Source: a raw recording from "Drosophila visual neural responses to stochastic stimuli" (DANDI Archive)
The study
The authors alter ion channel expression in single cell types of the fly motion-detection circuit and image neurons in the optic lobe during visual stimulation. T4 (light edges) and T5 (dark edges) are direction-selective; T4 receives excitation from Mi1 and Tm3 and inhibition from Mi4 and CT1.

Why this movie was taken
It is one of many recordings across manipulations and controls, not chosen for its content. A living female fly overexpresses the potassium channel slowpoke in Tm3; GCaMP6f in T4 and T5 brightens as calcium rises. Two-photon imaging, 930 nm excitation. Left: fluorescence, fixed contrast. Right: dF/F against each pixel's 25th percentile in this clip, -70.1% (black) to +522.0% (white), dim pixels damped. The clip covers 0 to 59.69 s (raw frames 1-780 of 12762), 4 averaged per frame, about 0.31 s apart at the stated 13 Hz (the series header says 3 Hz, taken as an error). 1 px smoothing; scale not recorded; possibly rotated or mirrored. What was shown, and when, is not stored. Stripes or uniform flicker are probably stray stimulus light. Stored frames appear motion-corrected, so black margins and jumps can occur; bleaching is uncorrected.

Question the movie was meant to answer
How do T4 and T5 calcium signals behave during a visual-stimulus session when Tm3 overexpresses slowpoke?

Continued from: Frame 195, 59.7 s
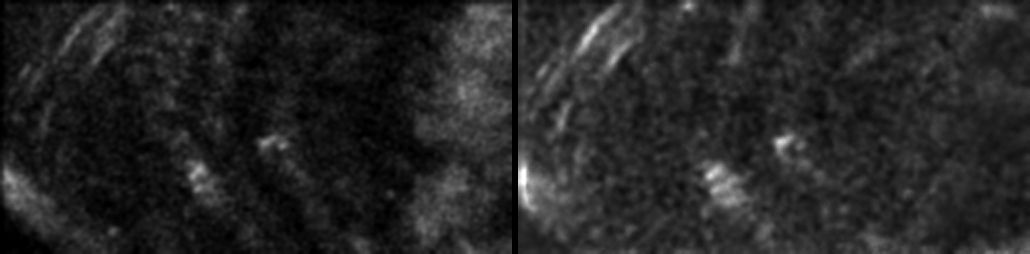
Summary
T4 and T5 neurons turn changing light patterns into direction-selective signals. T4 compares excitation from Mi1 and Tm3 with inhibition from Mi4 and CT1, while other inputs drive T5. GCaMP6f brightens as their calcium rises. The active tissue is probably four lobula plate layers, seen as four parallel bands beside a flank of T4/T5 cell bodies. The population starts near baseline and is first recruited at about 7.5 s. Waves then cross the map about every 12 s. At 11.1 to 12.6 s, 23.1 to 25.8 s and 59.1 to 59.7 s they run one way, mainly in the first and third bands. At 34.2 to 35.4 s and 46.5 to 47.7 s they run the other way, in the second and third. The fourth band is most active along its length at 8 to 9 s and 32.3 to 33.5 s. A branched group holds its calcium for about three seconds from 36.6 s. Some somata fill during the strong episode at 33 s and take several seconds to clear. Quiet periods lie between. Brain displacement complicates 17.8 to 19.4, 23.7 to 24.6, 28, 51.4 to 52 and 56 s.

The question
The movie answers this partly. With slowpoke overexpressed in Tm3, the T4/T5 population still gives strong, local, ordered calcium responses separated by quiet periods. They are visually driven: the sequence at 8.9 to 11.7 s returns almost site for site 48 s later, and two other flies with the same manipulation and a control carrying the slo transgene without a target cell respond at nearly the same times (about 12 to 13, 24, 34 and 46 to 47 s). Some direction preference also survives. The first band peaks at about +210 to +300% dF/F in waves running toward its fibre end but about +60 to +135% in the opposite ones; the second band shows +55 to +80% and +175 to +265%. The stimulus itself was not recorded, so tuning cannot be measured. Imaged regions differ between flies, so response size cannot be compared with the control. T4 and T5 of one subtype share a layer, so T5 could hide a T4 deficit.

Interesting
1. The first and second bands prefer opposite directions of travel, and the third answers both. The first two may be an opposing layer pair and the third may prefer an orthogonal or oblique axis. The band preferences are fairly certain for these five waves, the layer identities are not. Bars moving in known directions, with a layer marker and separate T4 and T5 drivers, would test this.

2. One branched group stays above half its peak for about three seconds (36.6 to 39.4 s), while the travelling waves leave each site in under a second. Its input may be prolonged, or calcium clearance may differ between cells. The persistence is certain, its cause is not. Repeated, timed local flashes, compared with controls and with voltage imaging, would separate these.

3. A few cell bodies brighten from about 32.6 s, peak near 34.8 s and fade over several seconds, while other cell bodies in the flank hardly change. Somatic calcium entry with slow clearance explains this better than a focus change, which would not decay smoothly or spare neighbours. A smaller rise near 13.5 s looks alike. Volumetric imaging with a calcium-insensitive red marker would confirm it.

